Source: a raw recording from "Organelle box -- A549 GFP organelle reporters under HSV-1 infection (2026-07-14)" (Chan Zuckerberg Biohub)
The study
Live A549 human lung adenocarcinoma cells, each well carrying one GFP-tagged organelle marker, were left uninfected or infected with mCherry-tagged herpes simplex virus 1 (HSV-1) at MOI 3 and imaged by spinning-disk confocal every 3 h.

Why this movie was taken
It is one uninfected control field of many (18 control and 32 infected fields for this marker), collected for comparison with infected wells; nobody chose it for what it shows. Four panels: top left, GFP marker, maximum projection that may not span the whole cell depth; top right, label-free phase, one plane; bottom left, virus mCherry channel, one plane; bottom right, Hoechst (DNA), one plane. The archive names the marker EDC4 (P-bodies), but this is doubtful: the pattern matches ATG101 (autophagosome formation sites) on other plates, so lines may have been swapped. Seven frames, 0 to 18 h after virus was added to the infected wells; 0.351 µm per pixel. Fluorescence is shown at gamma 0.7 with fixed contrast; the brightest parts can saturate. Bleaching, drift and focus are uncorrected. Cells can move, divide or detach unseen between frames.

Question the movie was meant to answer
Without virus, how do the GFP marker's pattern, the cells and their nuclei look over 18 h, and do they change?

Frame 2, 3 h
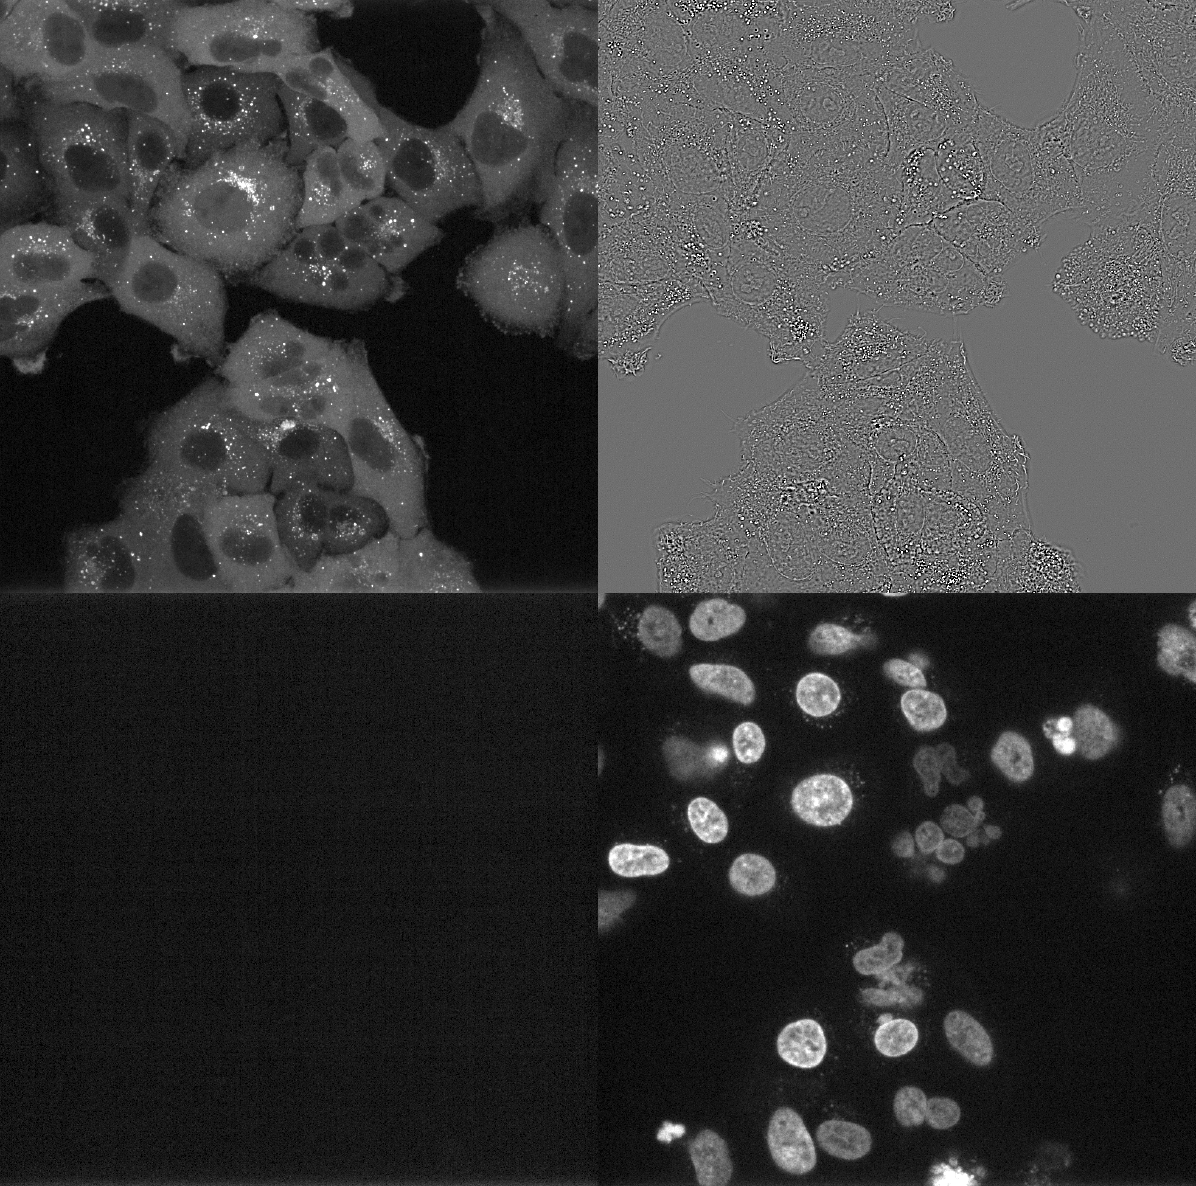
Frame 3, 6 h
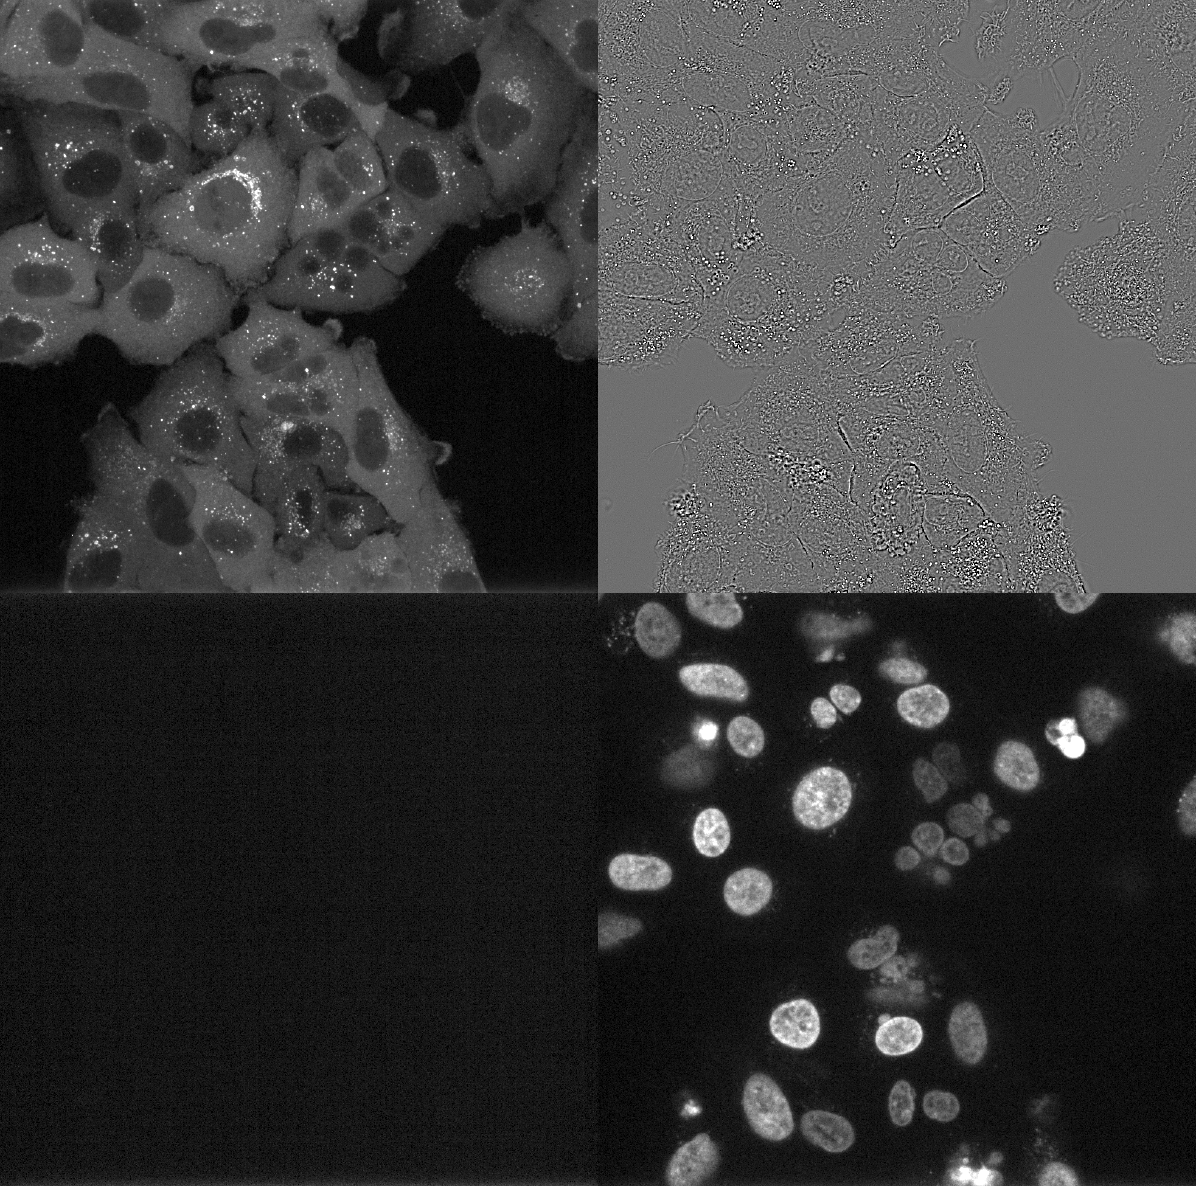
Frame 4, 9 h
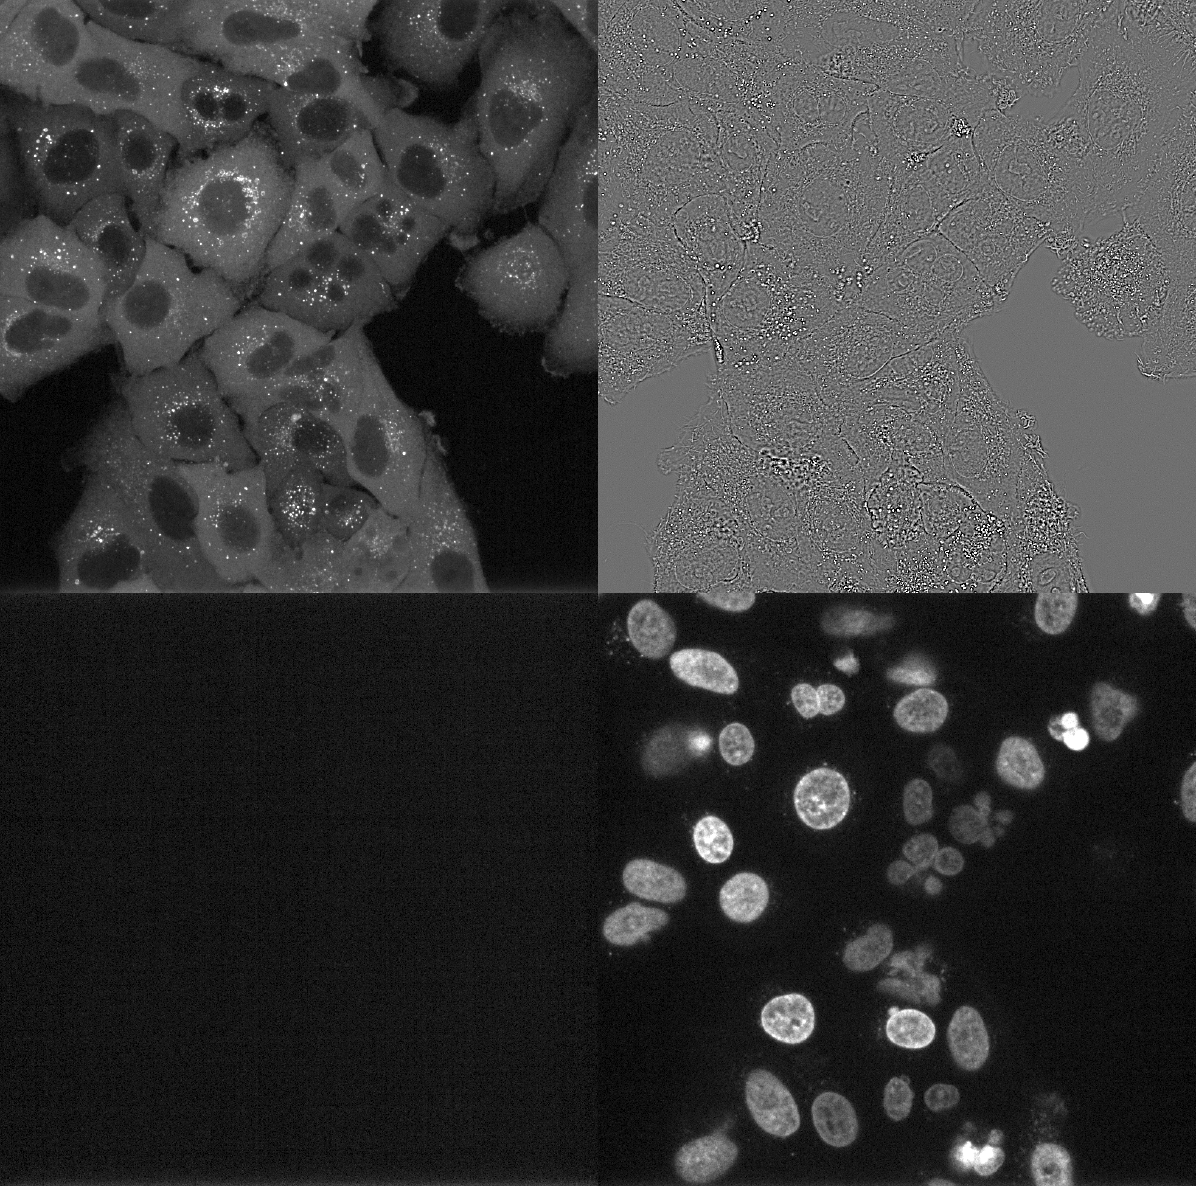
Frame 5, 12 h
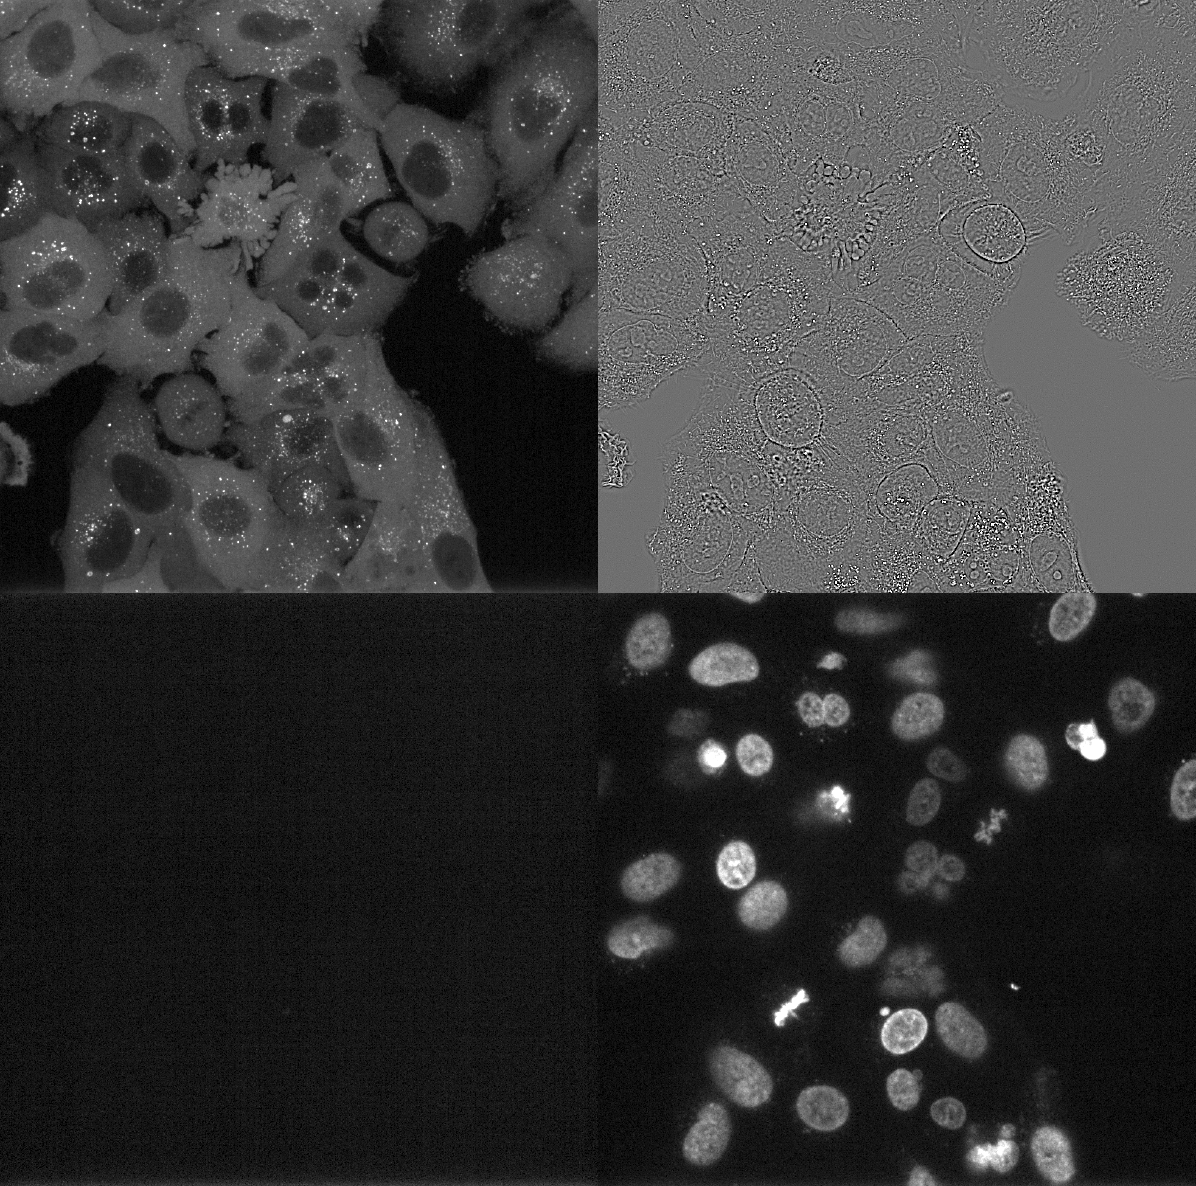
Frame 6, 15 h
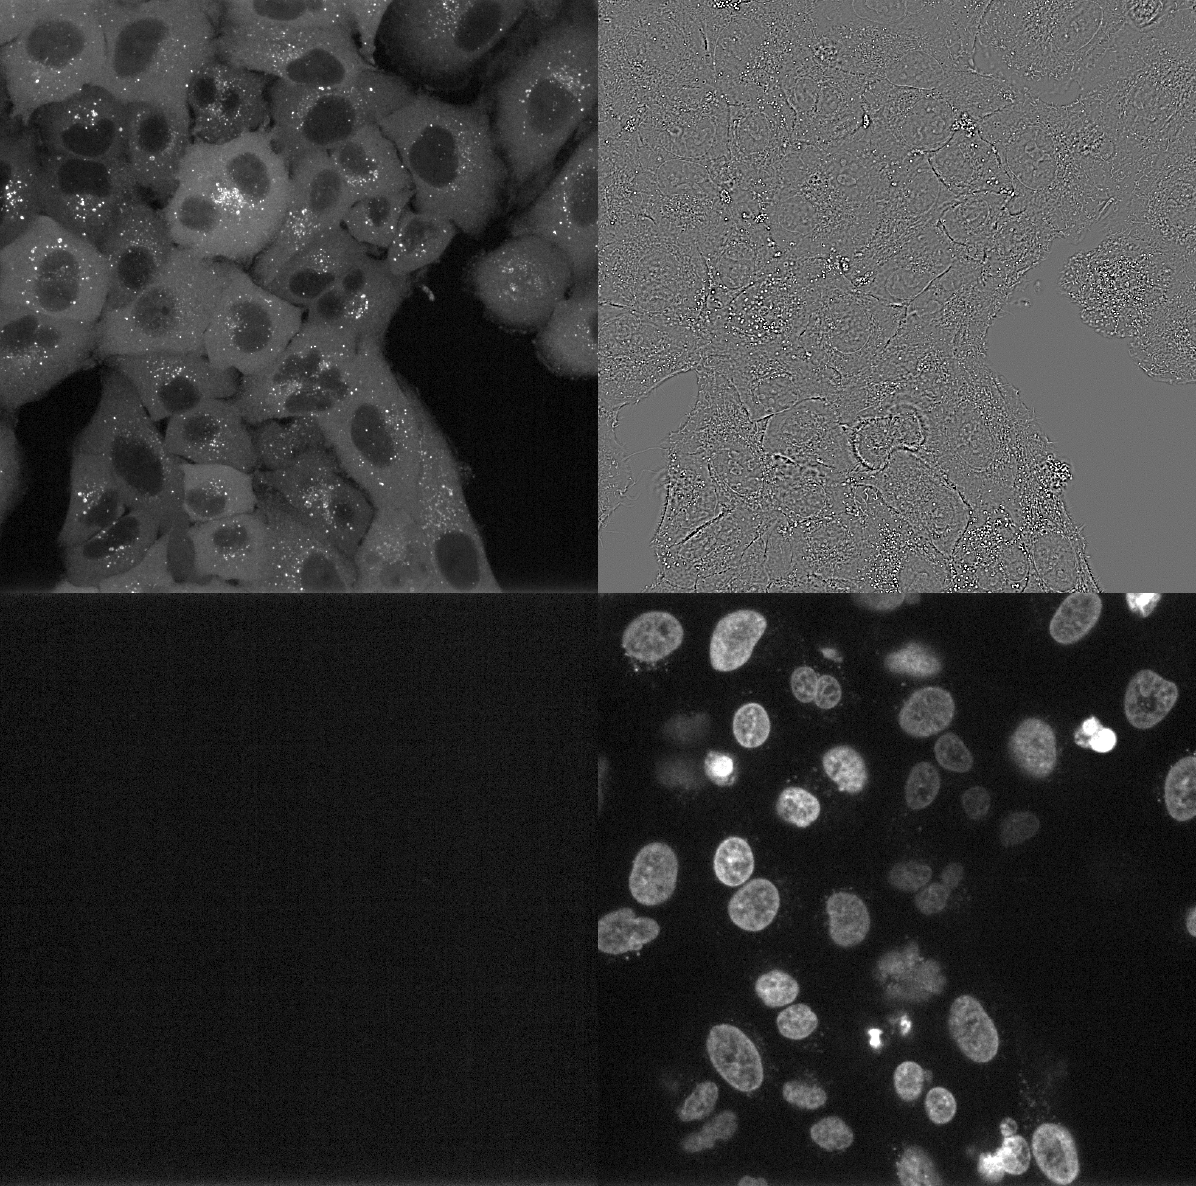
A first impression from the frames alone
A large GFP body sits on a micronucleus-like DNA dot, and one daughter has the same pairing after mitosis. From 3 to 12 h a bright GFP body lies on a compact DNA dot at the nuclear edge; it is not visible in anaphase/telophase at 15 h; at 18 h one daughter has a compact DNA dot with a bright GFP spot. Autophagic capture of micronuclei is known in other cells. Inference: the marker may be recruited to the same DNA body before and after mitosis, asymmetrically inherited. If so it would support ATG101 over EDC4. Engulfed debris or a projection overlap remain possible.

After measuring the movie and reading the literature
One small DNA body carries a green signal
In one uninfected lung cancer cell, out of four uninfected fields checked, a green body sits on a small DNA body and shrinks before the cell divides, but a faint red glow in the same place makes swallowed or digested debris at least as likely as the green marker seeking out a micronucleus.

What cannot be tested comes first. There is no z-stack here, no untagged cell for autofluorescence, no stain for lysosome, envelope or cGAS, and nothing was filmed inside the 3 h gaps. So cause, depth and identity across mitosis are untested. The claim rests on one cell and one division, in one of four uninfected fields examined.

Seen: a bright GFP body lies on a small DNA body at the nuclear edge at 3, 6, 9 and 12 h, and one daughter has such a pair at 18 h. A larger, dimmer version exists at 0 h. GFP there is two to four times its surroundings, and its size falls from about 5.7 to 2.9 µm by 12 h. The adjacent nucleus is dark in GFP, so Hoechst leakage is excluded. At 15 h, in telophase, no GFP body is seen, and a faint DNA smear there has GFP within the cell's range. The 18 h dot may therefore be a different body.

Could the processing make it? GFP is a projection and DNA one plane, so overlap without contact is possible. Five joint positions before division make it unlikely. Focus can explain some of the Hoechst rise, and projection limits can explain the loss at 15 h.

Elsewhere, none of 14 isolated DNA dot-frames in the four control movies reached comparable GFP, and a search for large GFP bodies found only puncta clusters in five other movies. A reported rate of 2-5% for LC3 would be missed with so few.

The virus channel gives a clue. In this virus-free well the body is faintly red at 0-12 h, whereas equally GFP-bright areas are not. At 12 h it is the strongest patch in 28 control field-frames. Against this, 21 other patches pass a lower cut, mostly off DNA, the 9 h value is marginal, and red is absent at 18 h. Some of the GFP signal may thus be autofluorescence before division, but the 18 h result does not fit a stable autofluorescent particle.

I favour an engulfed or digestive DNA-containing body (about 50%), with an autophagic or ruptured micronucleus as serious rivals (about 20% each). The reader's inference of marker recruitment before and after mitosis is not supported, and the data do not separate ATG101 from EDC4.

The nearest opened paper, PMC10112964, reports GFP-LC3 and BECN1 on micronuclei of untreated fibroblasts; PMC5596573 reports phosphorylated ULK1 there. Persistence of micronuclei through mitosis is usual. What would be new is only this marker on one body around one division. The record reports nothing of the kind.

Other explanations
1. Autophagic micronucleus with real marker recruitment, about 20%. For: site at the nuclear edge, GFP 2-4 times above cytoplasm, known biology. Against: red signal; GFP-negative isolated DNA dots (0 of 14 dot-frames); filled, not ring-like. The absence of red at 18 h is easier for this rival. 2. Ruptured or collapsed micronucleus binding cytoplasmic GFP protein, about 20%. For: homogeneous GFP on compact DNA. Against: GFP above cytoplasm needs binding; red unexplained before mitosis. 3. Two objects at different depths, about 9%. Against: the pair stays together at 5 times before division, and random cell patches exceed contrast 40 only 0.6% of the time in the main movie (0.3-1.9% in controls). For: GFP is a projection and DNA one plane, and no z data are available. 4. Bleed-through or display artefact, about 1%. Separate question: the 18 h dot being a new body rather than the inherited one, about 40%, compatible with any of these.

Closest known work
Nearest opened paper: PMC10112964 (passages): GFP-LC3 in 52% and BECN1 in 34% of nuclear buds and micronuclei of untreated mouse fibroblasts, some with Lysotracker. Same: an autophagy marker on small DNA bodies without infection. Differs: other markers, another cell type, populations rather than one body before and after division. PMC5596573 (passages opened): LC3 punctate on micronuclei, LC3-II and phosphorylated ULK1 reported there with gamma-H2AX in treated cancer lines; ULK1 is ATG101's partner. PMC3967805 (passages opened): LC3 and LAMP1 adjacent to micronuclei in HeLa and lens cells. PMC7471819 (passages opened) cites Rello-Varona 2012 (not opened) for GFP-LC3 or p62 on 2-5% of micronuclei. PMC7502055 (passages opened): most micronuclei persist through mitosis, expected in one daughter. PMC7352367 (passages opened): review, mainly yeast nucleophagy. PMC3485219 (one passage returned): not a match. Left as new, if real: ATG101 or EDC4 on one DNA body before and after one division, n = 1.

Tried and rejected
Bleed-through (nucleus dark in GFP). Chance overlap (random patches). DNA-dot detector in main and three controls: 250 candidates, many of them nuclear texture; this body was the only one above contrast 40 but was found only at 0 and 12 h and missed where it touches the nucleus, so its zero elsewhere is weak for nucleus-attached micronuclei. Reverse search for large GFP bodies: recovered this body at 3, 6, 9, 12 and 18 h, not 0 h; five hits beside DNA elsewhere (3 in B2_0, 2 in C2_3) were clusters of puncta by eye. Hot pixels as the red source: clipped and median versions keep it. Red-patch survey of all control frames (a check returned nothing). Whole-field registration of GFP and Hoechst gave weak correlations and was not used, so channel alignment was not independently verified.

